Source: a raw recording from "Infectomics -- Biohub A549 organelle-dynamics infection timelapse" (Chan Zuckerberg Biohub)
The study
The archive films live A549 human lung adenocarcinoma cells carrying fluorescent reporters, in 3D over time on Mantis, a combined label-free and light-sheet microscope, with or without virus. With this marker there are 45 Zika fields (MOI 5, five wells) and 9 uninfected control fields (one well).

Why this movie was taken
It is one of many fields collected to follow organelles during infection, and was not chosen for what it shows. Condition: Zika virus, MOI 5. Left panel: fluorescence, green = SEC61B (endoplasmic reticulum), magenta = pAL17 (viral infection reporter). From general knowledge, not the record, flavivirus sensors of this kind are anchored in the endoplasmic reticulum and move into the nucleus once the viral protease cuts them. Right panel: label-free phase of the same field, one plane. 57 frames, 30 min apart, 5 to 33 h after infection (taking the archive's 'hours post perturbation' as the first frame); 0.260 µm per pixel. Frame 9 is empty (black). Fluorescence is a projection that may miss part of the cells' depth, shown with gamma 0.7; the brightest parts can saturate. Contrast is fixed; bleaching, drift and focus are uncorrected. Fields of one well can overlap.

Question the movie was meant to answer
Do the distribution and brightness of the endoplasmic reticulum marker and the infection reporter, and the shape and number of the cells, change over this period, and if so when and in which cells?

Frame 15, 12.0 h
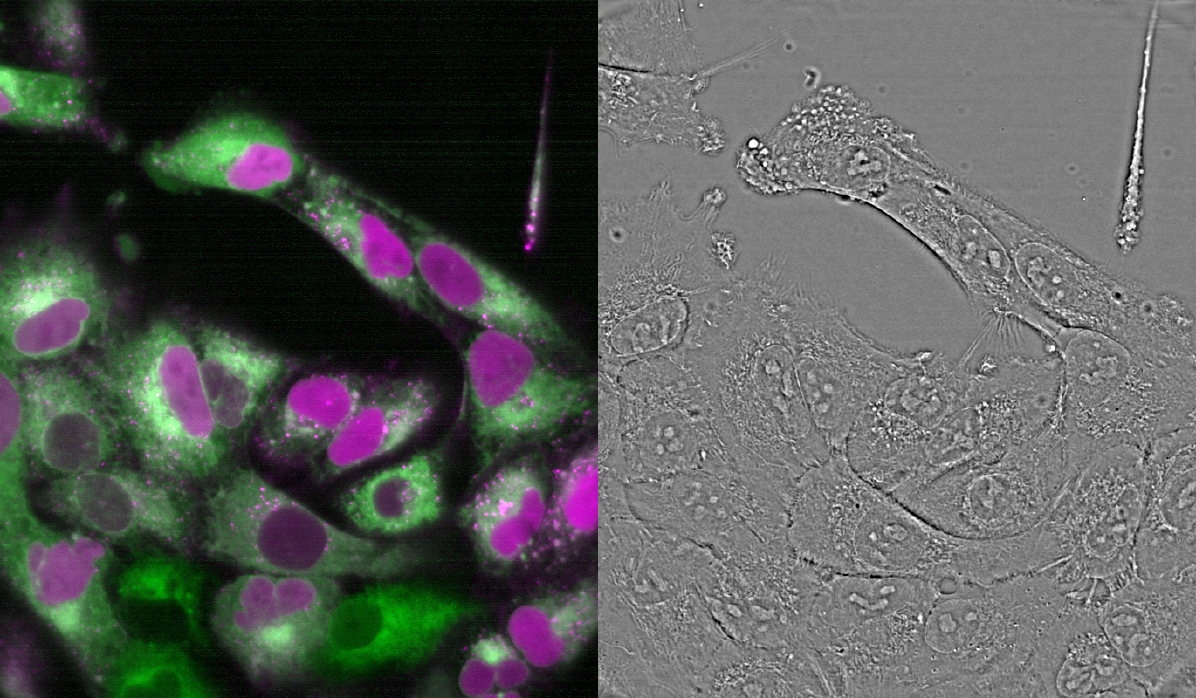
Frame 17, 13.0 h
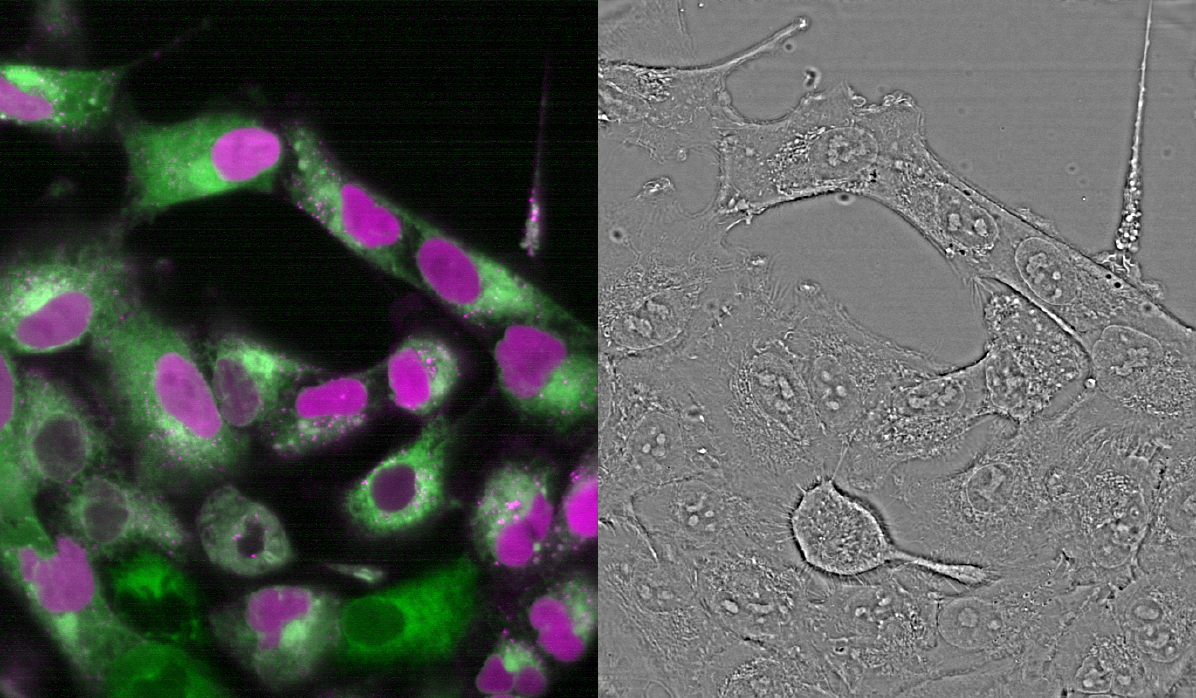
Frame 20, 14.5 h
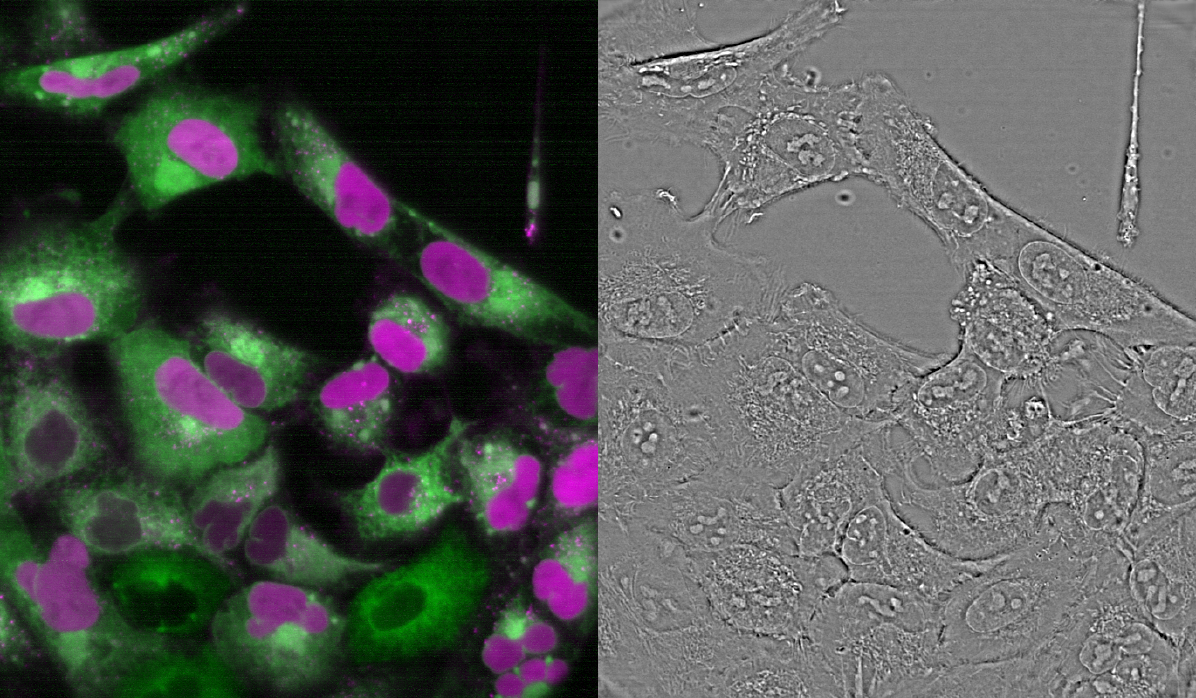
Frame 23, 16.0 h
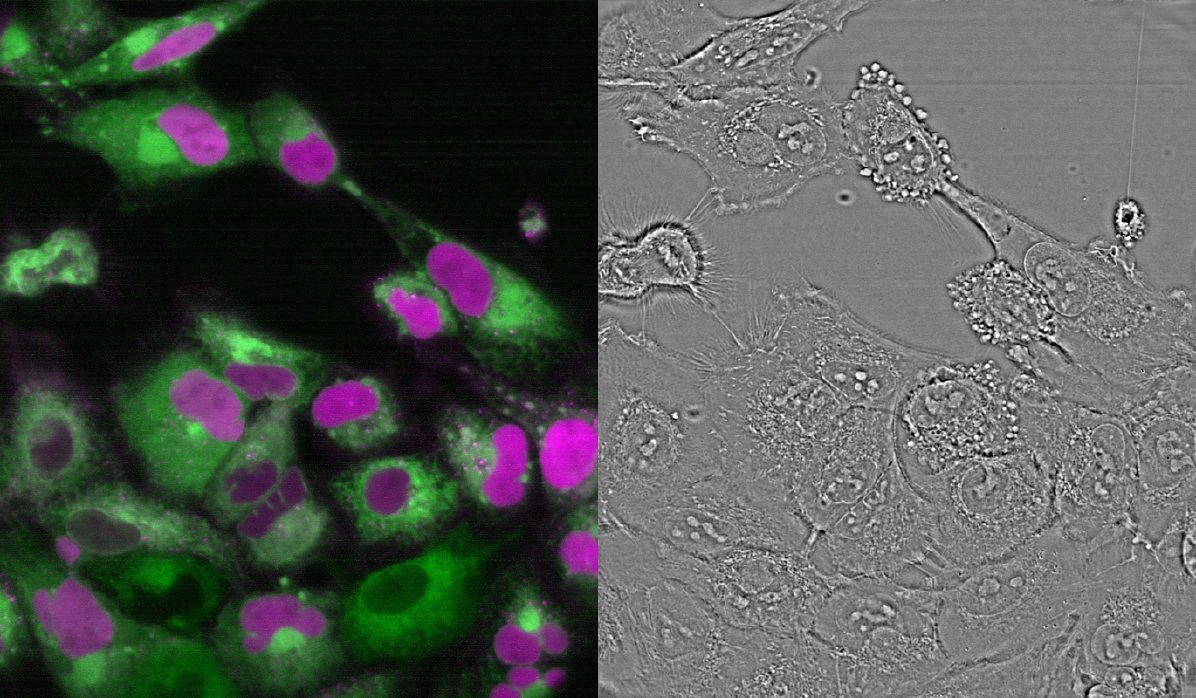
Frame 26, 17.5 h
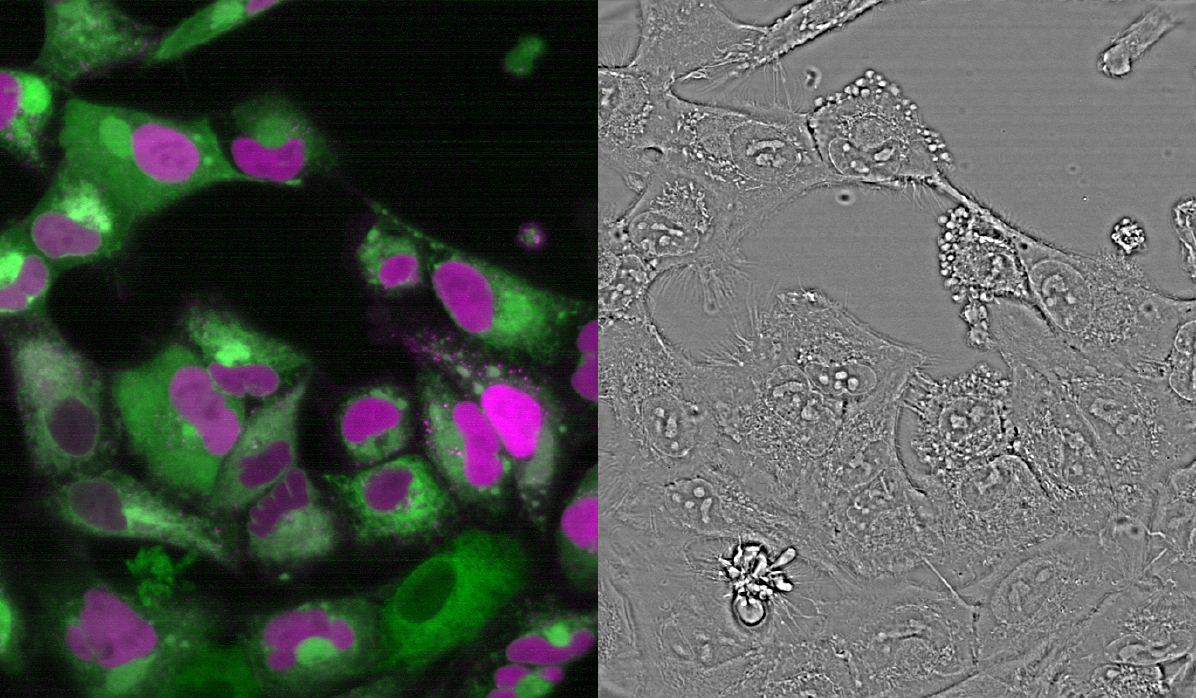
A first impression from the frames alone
SEC61B loses its network and nuclear rim, becoming a smooth haze with one small dense body. Seen: in these three cells SEC61B changes from a reticulum with a perinuclear gradient and outlined nuclear envelope to an almost featureless fill plus one compact body. In the large sheet cell this happens mainly between 13.5 and 14.5 h, and in the slowest cell between about 22.5 and 24 h. The recent sheet daughter pressed against the large cell keeps a reticulum in the same frames, so focus or projection is a poor general explanation. Two of the three smooth cells survive to 33 h. Established: SEC61B is a tail-anchored membrane protein and should stay on ER tubules and envelope. Inference: the ER has broken into fine vesicles or packed sheets, or SEC61B or its tag has been freed into the cytosol, for example by failed tail-anchor insertion or proteolysis. The notes describe only smoothing in the slowest cell and do not separate this state from the reticulum-plus-large-ball state. If SEC61B is partly soluble, later ER readings in these cells would mislead.

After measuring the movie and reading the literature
ER marker turns to haze in some cells
In three Zika-infected lung cells (clearly in two, weakly in one) the fluorescent marker of the endoplasmic reticulum changed from a mesh to a nearly even haze beside one bright compact body, and marker brightness inside the nucleus did not rise when this happened; what the haze is made of was not tested.

What the haze is made of could not be tested: there are no z-stacks, FRAP, second ER marker or electron microscopy here. What follows is what the pixels show.

SEC61B normally marks a net of ER tubules and the nuclear envelope. In this field many infected cells gather it into a bright perinuclear body and keep mesh around it. In three named cells the mesh itself fades, by eye in 3 of 3 and clearly by texture in 2 of 3. The slowest sheet cell is the best case: mesh is plain at 20.5-22.5 h and gone by 24.5 h, texture falls from 0.128 to 0.074, and cytosol brightness hardly changes (0.169 to 0.159). The spindle cell falls from 0.157 to 0.072, but few frames were measurable, its shape changed, and a second patch measure was too noisy to confirm it. The large sheet cell changes least (0.101 to 0.074). One reticular neighbour stays at 0.12-0.24, which excludes field-wide focus loss or bleaching as the cause. Rim loss is measured in only 1 of 3.

A small cut-free fragment should enter the nucleus. Nuclear green did not rise in 3 of 3 cells, though bleaching is uncorrected and a modest rise could be hidden; two nuclei were grey beforehand, so only the slowest cell is truly informative. Against a nucleus-excluded haze, the large cell's nuclear ratio reaches 0.75 at 30.5-31.5 h. I prefer, at about 45%, ER drawn into the body with a remainder too fine to resolve. A pre-existing diffuse pool and optical effects remain serious rivals. The projection itself could blur dense or thicker ER into a haze; reticular neighbours and the flat look of the slowest cell make this less likely but do not rule it out.

Similar cells are seen by eye in 2 of 3 other Zika movies, about one or two each, and none was recognised in two uninfected movies. Late smooth patches are commoner in infected fields (9-32%) than in controls (1-3%), but few cells supply them, and those in A3 lie in a dense body. A whole-cell screen did not separate the conditions. Dependence on infection is therefore suggestive only.

The record has no paper. The nearest opened work shows Zika concentrating ER perinuclearly and leaving a sparser network (PMC10754076); PMC7708840 shows a dense central matrix with the same marker protein. These account for the body. Nine searches did not find the smooth remainder, but only passages of three papers were read.

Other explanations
1) Release of a small soluble tag at the transition (proteolysis or failed insertion), about 12%. For: even fill to a sharp edge in A and C; B's late nuclear ratio. Against: nuclear signal did not rise in 3 of 3. Caveat: signal is not bleach-corrected; control cytosol medians fell over comparable windows by 17-24% (A and B window) and by 0-41% (C window) (different cells), so a modest rise could be hidden. A large cytosolic complex is not excluded.
2) Unmasking of a pre-existing diffuse pool or autofluorescence as network marker is cleared, about 20%. For: grey nuclei and hazy lamella in A before the change; grey nuclei in controls; B's late ratio. Against: C has a dark nucleus and keeps its cytosol brightness.
3) Optical: projection of dense ER, cell thickening or local focus, about 23%. For: a projection that may miss depth; A changes shape; B is mainly a gradient change; some control cells score smooth. Against: reticular neighbours in the same frames; C looks broadly flat in phase.

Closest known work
Nearest, opened at passages: PMC10754076, superresolution live imaging of Zika-infected HeLa cells with an ER marker; clusters merge into a perinuclear main replication compartment (more than 80% of infected cells at 32 h) and networks become sparser. Same: the perinuclear body. Left as possibly new: a smooth haze in place of the remaining network.
PMC7708840 (opened at passages): fixed U87 cells, Sec61beta-GFP, Zika; dense crescent-shaped central tubular matrix. Same marker protein; no diffuse state in the passages read.
PMC9640912 (opened at passages): live dengue protease and ER reporter; perinuclear ER signal rises with infection. No loss of network in the passages read.
PMC2668765 (abstract only): NMDA causes reversible ER fission into vesicles in neurons; non-viral precedent.
PMC8435300 (abstract only): electron tomography of Zika-infected glioblastoma cells, deranged ER in viral factories.

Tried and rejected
Rim metric: no change in B or C; it includes neighbours. Whole-cell texture screen: did not separate conditions; below 0.07, 0-5% in most infected bins (up to 13%, A3) and 1 of about 155 control cell measurements; below 0.08, up to 22% (2 of 9) in one control bin. Its lowest-scoring control crops still look mottled. Patch screen: A3 excess traced to a dense body and not counted; A4 dominated by one cell. Patch texture in A too noisy to confirm. Field-wide focus, bleaching and saturation rejected as causes of texture loss: a neighbour stays reticular, and saturated green pixels are at most about 0.1% in transition frames checked.

